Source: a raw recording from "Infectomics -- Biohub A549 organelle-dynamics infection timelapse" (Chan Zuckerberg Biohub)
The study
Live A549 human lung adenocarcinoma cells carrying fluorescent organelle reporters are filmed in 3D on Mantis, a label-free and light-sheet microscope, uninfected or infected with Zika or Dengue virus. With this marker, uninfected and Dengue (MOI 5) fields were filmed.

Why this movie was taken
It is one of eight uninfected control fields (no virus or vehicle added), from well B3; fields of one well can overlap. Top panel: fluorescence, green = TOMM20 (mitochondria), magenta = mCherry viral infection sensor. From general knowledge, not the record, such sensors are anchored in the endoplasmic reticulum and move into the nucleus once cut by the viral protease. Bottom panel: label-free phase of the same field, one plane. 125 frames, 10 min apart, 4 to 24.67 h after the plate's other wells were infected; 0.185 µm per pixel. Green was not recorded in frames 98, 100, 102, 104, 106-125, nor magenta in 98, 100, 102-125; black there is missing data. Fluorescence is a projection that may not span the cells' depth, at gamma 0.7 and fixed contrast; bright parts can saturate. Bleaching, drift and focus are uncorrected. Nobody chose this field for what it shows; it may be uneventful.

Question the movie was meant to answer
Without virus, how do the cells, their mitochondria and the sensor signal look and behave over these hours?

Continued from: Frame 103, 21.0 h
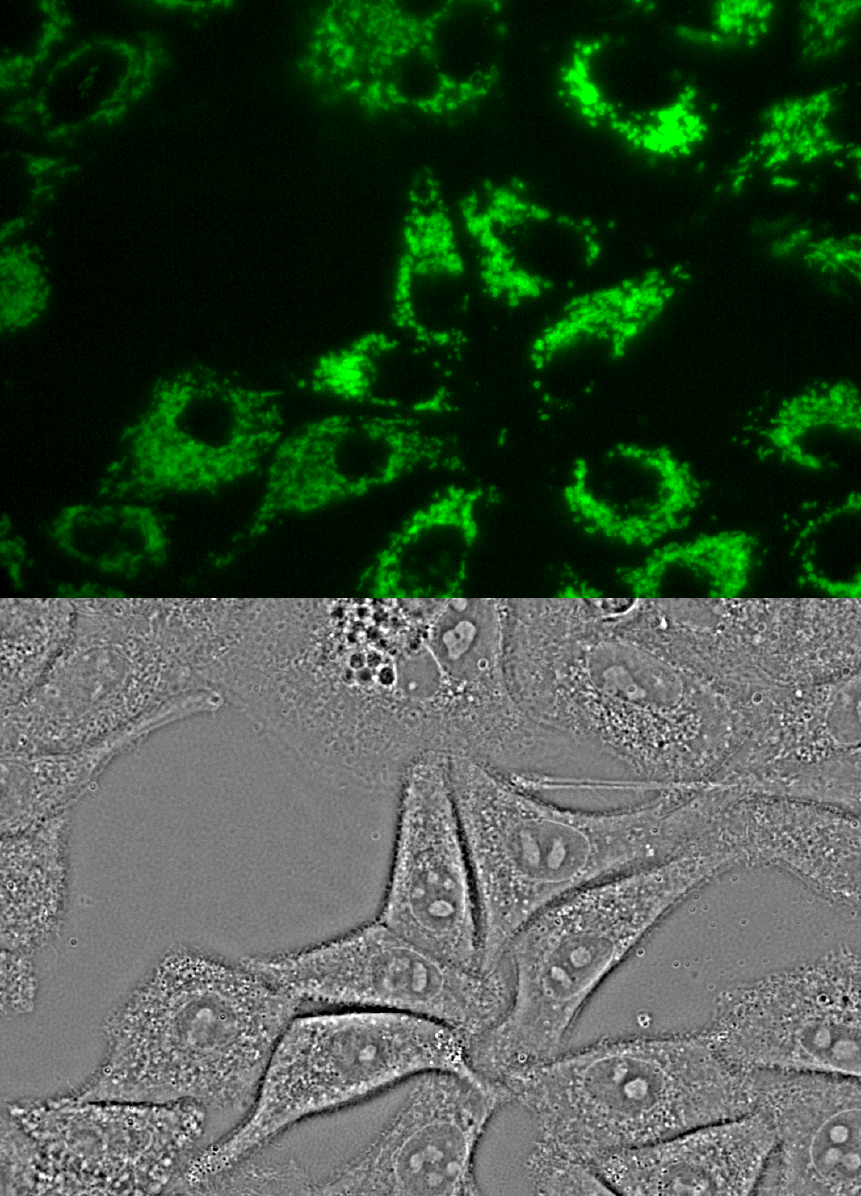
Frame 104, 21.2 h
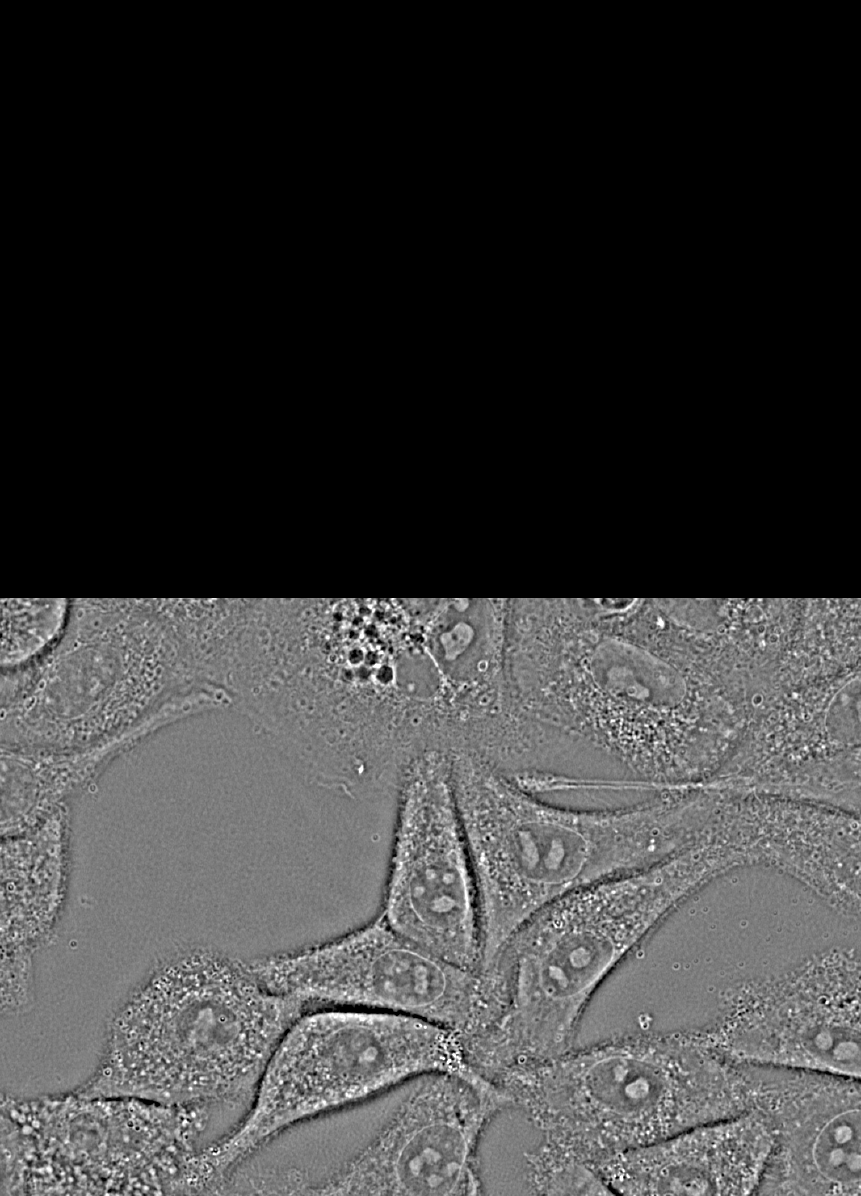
A cell in the upper left corner rounds up, almost certainly for mitosis, which would add another division to this uninfected field. At 21.0 h it was flat and granular; ten minutes later its visible part has a strongly curved, sharply contrasted border, as expected when cortical tension and loosening adhesions lift a cell. Its neighbours keep their normal contrast, so a focus change alone would not explain it. Most of it lies outside the field, so chromosomes cannot be judged.

At lower left, the post-mitotic daughter spreads further: its tapered left end now broadens to the field edge and its outline blends more with the substrate. Small blebs remain and nucleoli are still unclear.

The taut cell keeps its cluster of refractile granules in the stretched neck, with its nucleus and nucleolus unchanged. The vesicle-laden cell raises a small fold at its lamellar edge, probably a ruffle.

Without fluorescence, mitochondria and sensor cannot be assessed.

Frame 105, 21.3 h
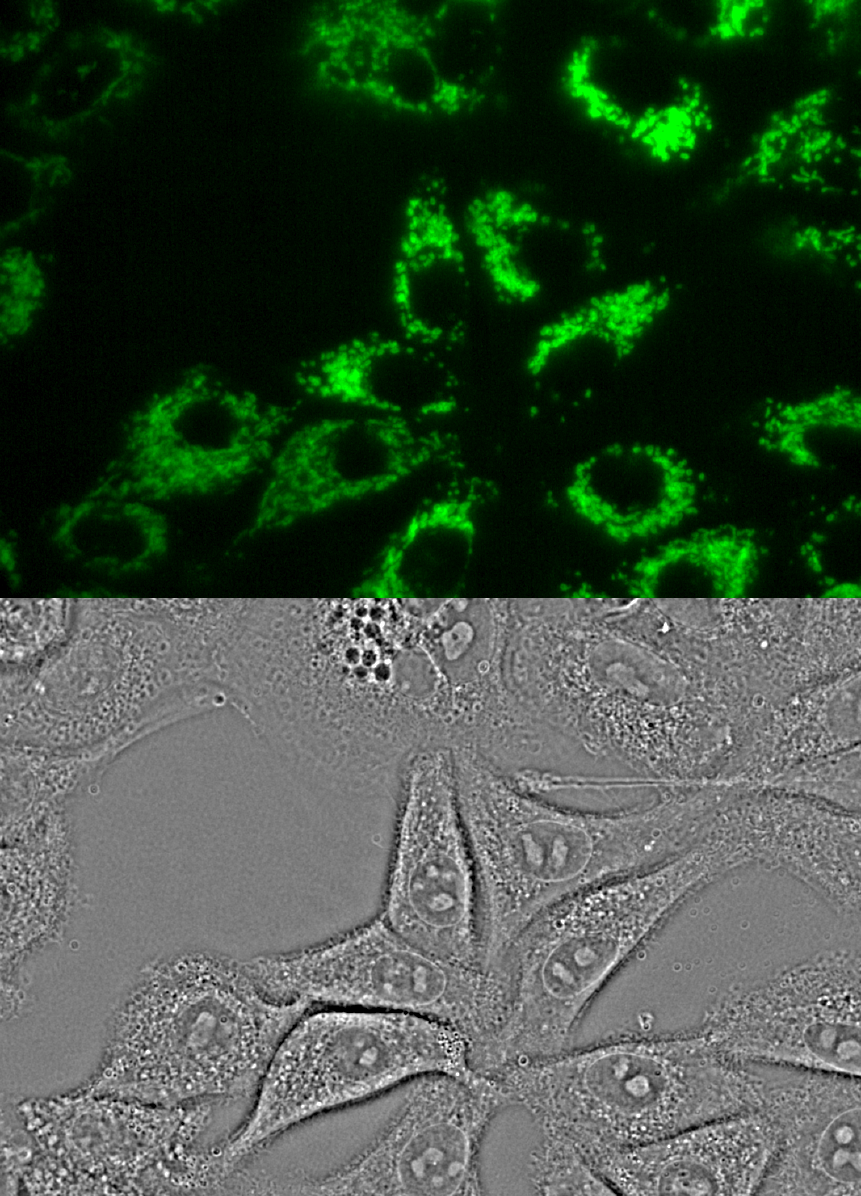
The rounded mitochondria persist, but only in some cells. In the central daughters, the left cell's daughters and the sensor-bright cell below, TOMM20 outlines separate rounded bodies, whereas the dimmer taut cell and its left neighbour keep finer, more thread-like networks. Rounding may follow reporter level, because more fluorophore could mean more light damage or import disturbance; illumination may also differ across the field. Clear nucleoli show that the affected cells remain in interphase, without obvious signs of death.

The upper-left corner cell is still lifted behind a dark border, and its edge is now lumpy with small bright protrusions. This fits the onset of cortical blebbing as a rounded cell leaves metaphase; the slightly softer contrast here reflects a small focus change across the field.

At lower left, mitochondria still encircle the post-mitotic daughter's probable nucleus while marginal blebs remain. The taut cell's granules stay crowded in its neck. The sensor was not recorded.

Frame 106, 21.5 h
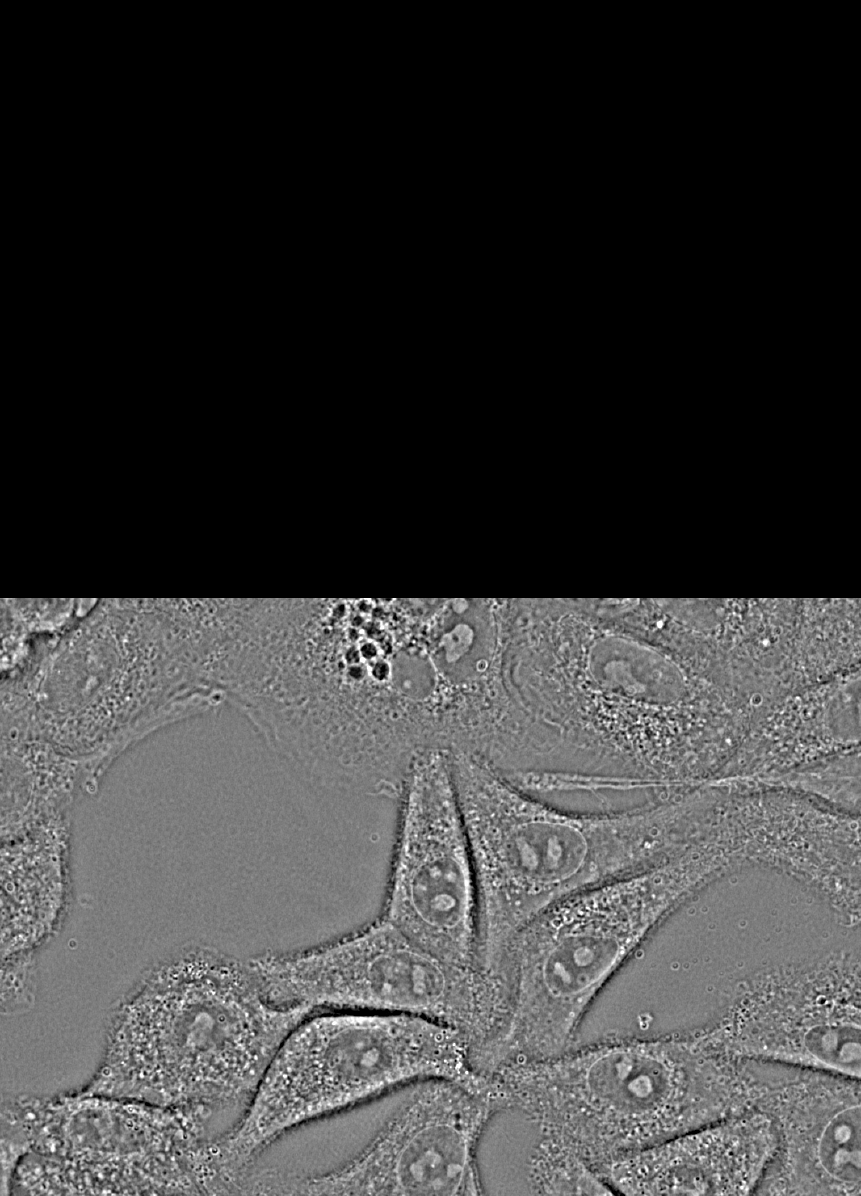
The upper-left corner cell is leaving mitosis: its visible part is now two lobes with bright blebs along a scalloped margin and a notch between them, as expected when the cortex contracts at a cleavage furrow and the poles bleb. It was smooth and rounded twenty minutes earlier, so the sequence is rounding, blebbing, then splitting, although the field edge hides most of it.

The other cells stay attached and in interphase, with only their margins and thin connections changing. The central daughters and their neighbours keep smooth nuclear outlines and clear nucleoli. The upper central daughter's top edge is now more sharply contrasted and concave below the tether, whose beaded end looks smoother, perhaps because both are under tension. The taut cell's granules remain in its neck, a little less tightly packed.

At lower left, the post-mitotic daughter remains spread around a probable nucleus, and its lower border is better defined, consistent with slow recovery.

TOMM20 is not recorded from here on, so whether the rounded mitochondria recover cannot be learned from this movie.

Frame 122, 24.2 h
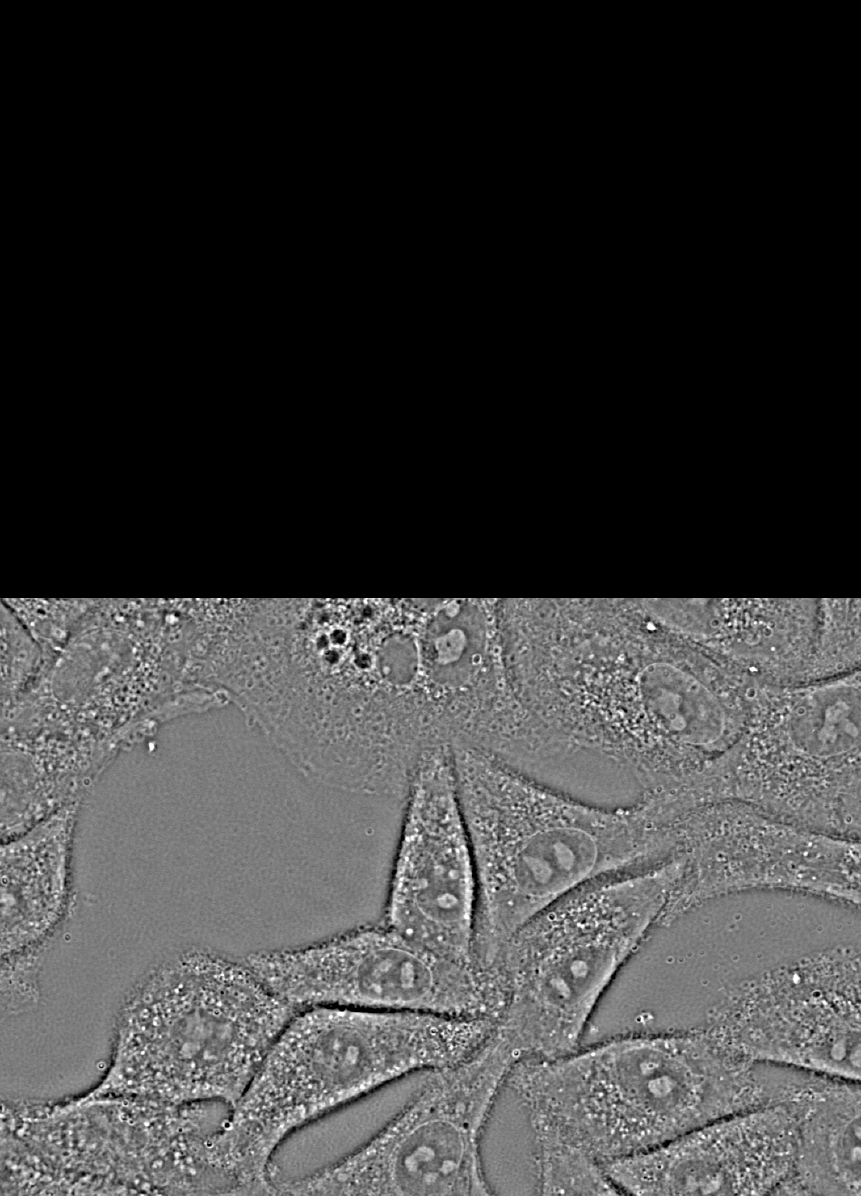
The migrating cell finally gives up its tether. After hours of slow thinning, the strand still lies straight at 22.2 h but is gone beside the upper central daughter by 22.3 h, leaving a bare gap and a small bright remnant. Such quick loss fits failure of the last adhesions followed by elastic and actomyosin recoil, though breakage is possible.

The upper-left corner cell completes its division: by 21.7 h two rounded bodies meet at a sharp V-shaped cleft, and from about 22.0 h they flatten and become granular, so control cells still divide late in the movie.

The taut cell's right end becomes blunter after about 22.5 h and its left end broadens; the granules once packed in its neck spread out as the neck widens, so strain there has probably relaxed, with the nucleus and nucleoli intact throughout. The lower central daughter's upper taper also separates from the arching neighbour, giving each a distinct border.

At lower left, the post-mitotic daughter is flat and granular, without obvious blebs, so it survived division, although its nucleoli remain unclear.

Central cells keep clear nucleoli, showing no sign that the earlier rounded mitochondria led to death.

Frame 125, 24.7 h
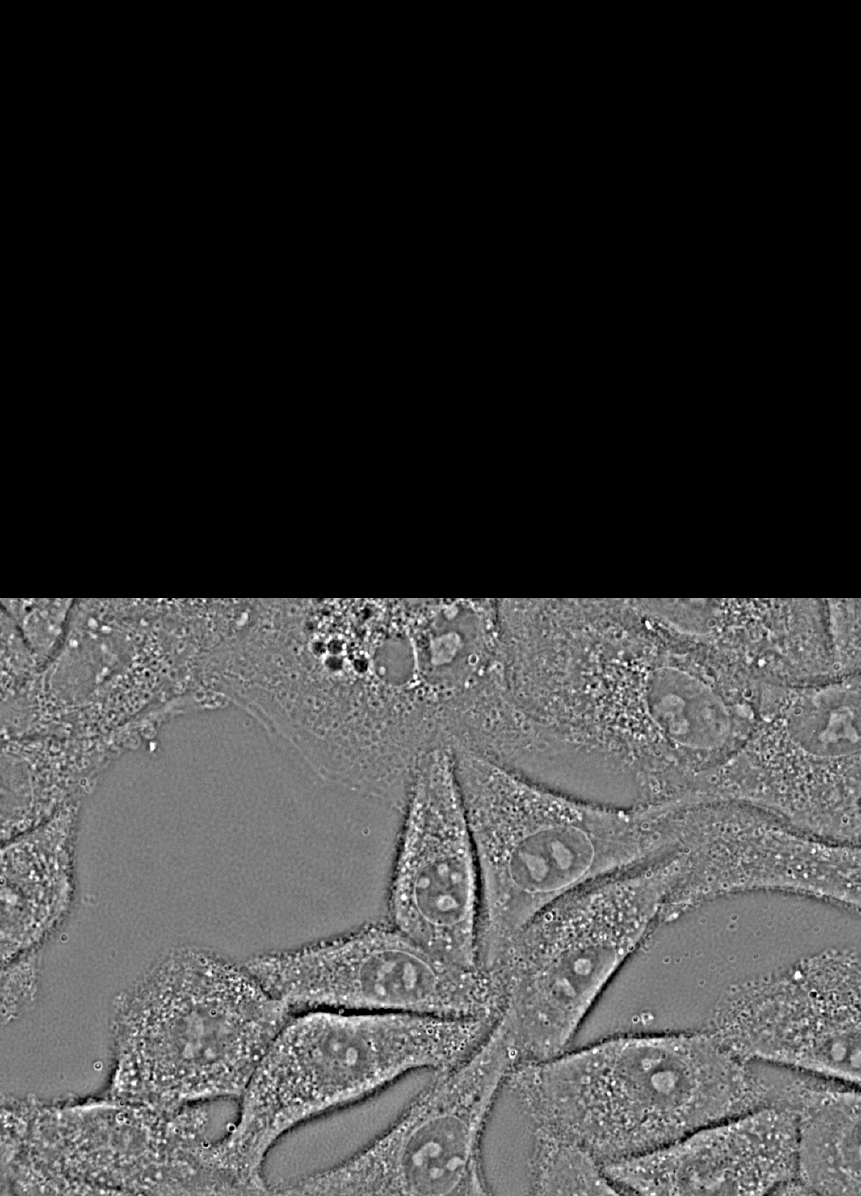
The cells end the movie attached, in interphase and still working their margins, with no new division or death in this last half hour. A thin lamella from above folds over the gap beside the upper central daughter at 24.3 h and is flat again by 24.5 h, most likely a passing actin-driven ruffle. By 24.7 h the vesicle-laden cell carries a long fine fold along its lamella facing the bare substrate, probably another ruffle. Its large vesicles jostle but stay clustered beside the nucleus.

The central daughters and the left cell's daughters keep smooth nuclear outlines and prominent nucleoli, so they have outlasted the ring-shaped mitochondria by about three hours, though whether those recovered is unknown. The lower-left post-mitotic daughter stays flat and granular.

Without virus, then, these cells divide, migrate, bleb and reshape mitochondria, while mCherry gave a dim nuclear baseline as long as it was recorded. None of these alone would indicate infection.

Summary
These uninfected A549 cells kept growing, moving and dividing from 4.0 to 24.7 h. Actin-driven protrusion and adhesion release reshaped their margins. One cell left the shared process by 7.5 h, and a migrating cell lost a long tether between 22.2 and 22.3 h. Mitochondria followed these changes only loosely, entering and leaving tapers, probably along microtubules.

At least nine cells passed through mitosis or probably did so, from about 10.0 h to 21.7 h, though some sisters lay outside the field. In the right-hand cell of the original pair, mitochondria broke into fragments, surrounded an organelle-poor centre and became tubules again in the daughters (11.0–11.8 h). The left cell rounded at 17.0 h and had divided by 17.2 h. Blebbing during mitotic exit was followed by re-spreading, within half an hour in one daughter but only after nearly two hours in the left-edge daughter (14.0–15.7 h).

From about 17 h, TOMM20 outlined rounded, dim-centred mitochondria in several interphase cells. These persisted to 21.3 h, its last record. I saw no clear death, and most cells kept nucleoli to the end.

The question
The movie answers it partly. Phase shows throughout that uninfected cells stay attached, proliferate and ruffle; bare substrate shrinks from roughly half of the field at 4.0 h to under a fifth at 24.7 h. TOMM20 shows perinuclear tubules at 4.0 h, fragments in mitosis at 11.0–11.2 h, and rounded bodies in some cells from about 17 h. The sensor stays mostly in perinuclear puncta with dim nuclear signal and, later, thin nuclear rims (4.0, 13.8, 20.3 h). In two undivided cells the nuclear signal fell by about a third from 6.7 to 20.7 h, its last record, so there is no nuclear rise. Two other movies of the dataset help read this: sensor-free cells of another well have nuclei at background level, so the dim baseline is mCherry, and nuclei in a Dengue field grew several times brighter by 16 h. Out-of-focus light, focus shifts and bleaching still prevent a firm nuclear concentration, and neither channel covers the last three hours.

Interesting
First, mitochondrial rounding differs between neighbours. At 21.0 h the central daughters and the left cell's daughters have rounded bodies, whereas the taut cell and its left neighbour keep finer networks. The finer-networked cells are dimmer in TOMM20 and were not seen to divide, so reporter level and division history are confounded. Similar bodies appear at 20.7 h in uninfected cells of another well without the sensor, so the sensor is not needed for them. I am fairly sure of the difference, not its cause. Varying light dose, sorting by expression and adding a membrane-potential dye would test it.

Second, the sensor-bright neighbour's daughters differed in brightness after its puncta lay to one side in mitosis (11.3–11.7 h). Uneven lysosome inheritance could create cell-to-cell sensor variation. I am moderately confident; 3D tracking with a lysosome dye would test it.

Third, the vesicle-laden cell holds a large, smooth round body beside a nucleolus-bearing nucleus (13.8–24.7 h). It could be a vacuole or a second nucleus out of focus; I cannot decide. DNA, lipid and LAMP1 staining would identify it and the vesicles.

